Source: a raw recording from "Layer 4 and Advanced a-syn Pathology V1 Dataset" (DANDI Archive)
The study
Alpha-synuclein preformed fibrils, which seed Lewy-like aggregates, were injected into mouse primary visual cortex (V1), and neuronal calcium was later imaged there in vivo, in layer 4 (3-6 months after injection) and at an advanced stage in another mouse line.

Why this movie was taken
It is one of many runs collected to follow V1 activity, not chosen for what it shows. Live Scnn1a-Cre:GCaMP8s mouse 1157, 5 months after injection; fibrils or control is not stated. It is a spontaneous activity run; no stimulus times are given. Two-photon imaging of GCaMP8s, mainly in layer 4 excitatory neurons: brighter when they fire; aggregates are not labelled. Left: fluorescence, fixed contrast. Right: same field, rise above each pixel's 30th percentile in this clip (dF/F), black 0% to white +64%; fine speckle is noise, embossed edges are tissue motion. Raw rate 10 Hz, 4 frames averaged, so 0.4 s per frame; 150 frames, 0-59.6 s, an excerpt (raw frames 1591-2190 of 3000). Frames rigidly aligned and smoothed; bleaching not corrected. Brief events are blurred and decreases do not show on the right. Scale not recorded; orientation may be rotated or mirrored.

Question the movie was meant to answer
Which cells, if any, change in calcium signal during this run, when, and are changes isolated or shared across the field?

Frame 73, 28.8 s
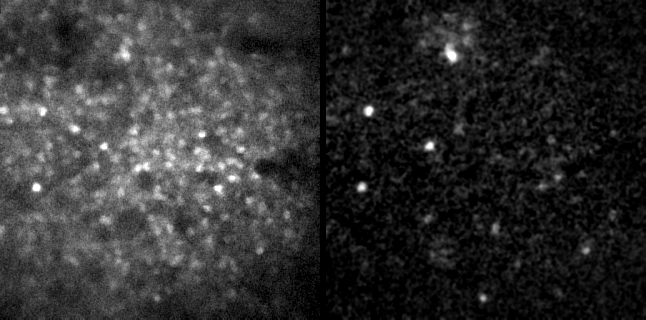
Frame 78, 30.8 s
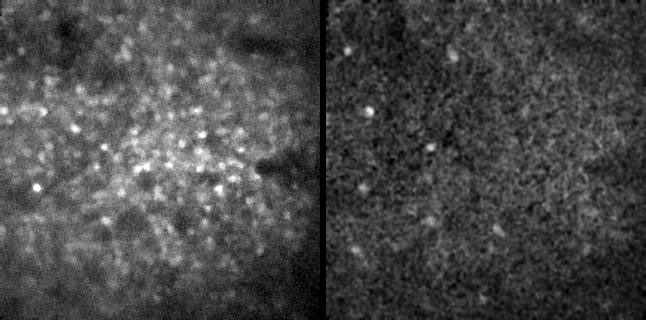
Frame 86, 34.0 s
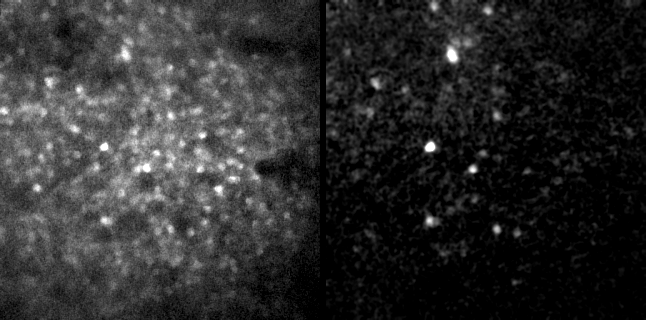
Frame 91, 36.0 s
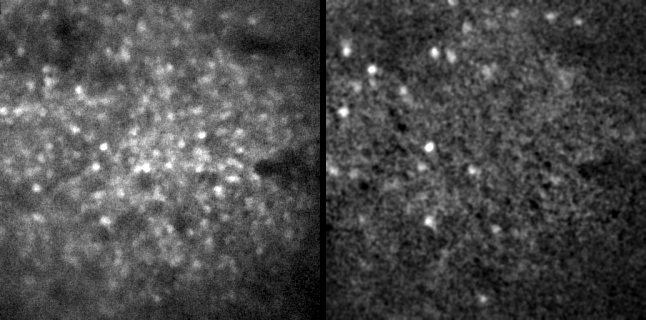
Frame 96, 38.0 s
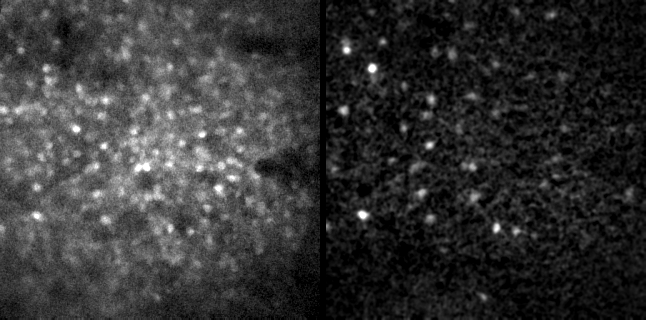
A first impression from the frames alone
A widely separated pair of neurons is co-recruited twice and shares one long active epoch. Frames: both somata are strong at 28.8 s, both remain weakly raised at 30.4-30.8 s, and both are very strong again at 33.6-34.0 s. They stay raised together, with different amplitudes, through 35.6-42.4 s, and signal persists at both places at 44.0 and 46.8 s. Neither is prominent in the frames shown from 11.6 to 26.8 s. A third neuron that rose with them at 28.8 s fades to weak by 34-36 s and drops out. The notes describe each event but not the repeated pairing. Inference: common input, or membership of one ensemble, would couple them better than local spread, because many cells between them stay quiet. Chance pairing among many active cells is the main alternative.

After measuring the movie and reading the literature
Two distant neurons switch on together, twice
In a one-minute recording of mouse visual cortex, two nerve cells about a third of the picture apart, both quiet for the first 28 s, lit up in the same 0.4 s frame on two occasions 5 s apart and faded together; this probably reflects shared drive to a small group, but two events cannot fully exclude coincidence within a busy period.

The decisive test, partial correlation and lag at 10 Hz over the full run, could not be made: only 600 of 3,000 raw frames are here, averaged to 0.4 s. What follows concerns one pair and two events.

Two neurons in mouse V1, one beside hazy tissue near the top (A) and one left of centre (B), lie about 30% of the field apart. Both are flat for 28 s, step up in the same frame at 28.4 s, partly decay, step up again in the same frame at 33.6 s, and fade until about 44 s. So 2 of 2 clear onsets are shared. One detail fails: by 46.8 s only B is above its surroundings.

The steps are not motion or focus: inactive regions do not jump and shift is below half a pixel. Spread through tissue is unlikely: five of six ROIs in between stay nearly flat, and one rises modestly at the second event.

Is it more than luck? Partly. With each trace freely shifted in time, the best pair anywhere reaches this coupling in 0.2-1.2% of surrogates, and a distant pair with two large joint onsets appears in 1.5%. Removing the population average leaves r = 0.86, highest of 2,775 pairs, so the first reader's refutation is not met. But the field was busy then. Surrogates that keep onsets within that epoch give 0.02-0.10, and shifting whole onset trains by 2-5 s gives 0.12-0.25, tests with little power. Two events cannot settle it.

'Pair' is too narrow. A third neuron (E) steps up at the second event and follows both (r = 0.81, 0.86), while the neuron that joined the first event has no second onset. At each event 3 of 75 active ROIs show large onsets. A small, loosely recruited group is the likelier description. Its cause (common input, wiring, movement, arousal) is untested.

Of five other movies, none can test this pair. The sister recording overlaps the field but misses B, and in the shared strip pair correlations did not carry over, in only ten cells. Comparable pairs exceed chance in one movie, match chance in one and are absent in three.

Co-active V1 neurons found against shifted surrogates, including ensembles seen in one session only, are known (PMC8376248), and spontaneous correlation depends weakly on distance (PMC4338011). Fibril-related synchrony is reported elsewhere in cortex (PMC8643497), but this mouse's injection is unknown. What remains is one more example, in a layer-4-targeted line: real, and ordinary.

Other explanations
1. Chance overlap of two cells during a busy epoch. For: two events only, chosen by eye, up to 21 active cells per frame near 37.6 s; density-respecting p values of 0.02-0.10. Against: same-frame onset both times, search-corrected free-shift p of 0.002-0.015. About 20%.

2. A global state change alone (arousal, movement). For: many cells are active at 28-42 s. Against as a full account: coupling survives removing the mean and 3 components, and only 3 of 75 active ROIs have large onsets at each event. It could still be the trigger. About 10%.

3. Motion, focus, brightness, display or averaging artefact. Against: inactive ROIs do not jump, shifts are under 0.5 px, and the spots are compact in the raw panel. About 2%.

4. Local spread or one cell's processes seen twice. For: haze near A rises with it (annulus to 31%; ROI (141,42) joins both events), and one of six intermediate ROIs rises 0.145 at event 2. Against: both are round somata, the other ROIs between are nearly flat, no lag is seen. About 3%.

5. A fibril effect (hypersynchrony). Untestable: injection is not stated, aggregates are not labelled, controls cannot be identified.

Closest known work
Nearest: PMC8376248 (opened, passages). Spontaneous activity in awake mouse visual cortex layer 2/3; significantly co-active pairs found against circular-shift surrogates and grouped into ensembles, some lasting weeks, some seen in one session only. Same: spontaneously co-active V1 neurons, same kind of test. Differs: layer 2/3, repeated 5-min sessions, no fibrils. What is left as new: only this one example in a layer-4-targeted line, in a mouse of unknown treatment.

PMC4338011 (opened, passages): spontaneous pairwise correlations in mouse V1 layer 2/3 depend only weakly on distance (r = -0.06 to -0.07) and rise under anaesthesia. Differs: population averages.

PMC8643497 (opened, passages): fibril-seeded mice, somatosensory layer 2/3; pairwise correlations raised during whisking, not when stationary. Differs: striatal injection, other area and layer, group comparison with controls.

PMC4725109 (abstract opening only): factors governing pairwise correlations in cat V1, including distance.

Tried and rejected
Rejected: motion or focus jump; population mean or three components as the whole cause; spread through the tissue between.

Came out against or gave no support: epoch-respecting surrogates are borderline, 0.02-0.10, with whole-train shifts 0.12-0.25; pair structure did not repeat in the shared strip; no such pair in 3 of 5 other movies and chance level in a fourth; A not above noise at 46.8 s.

Not usable: the 6-month movie of this mouse could not be registered (best 0.29, like other mice). The correlation 'outside' the epoch (0.62, rank 36) includes the shared tail after 46.8 s. Onset coincidences at frames 56 and 120-121 may include motion.

Could projection, averaging or excerpting produce it? The rises are in the fluorescence panel, so the 30th-percentile display is not the source. Averaging 4 raw frames makes onsets up to 0.4 s apart look simultaneous, so true synchrony is untested. The clip is 600 of 3,000 raw frames, so the pair may be unremarkable over the whole run. A single optical plane cannot exclude out-of-focus light in A's haze.

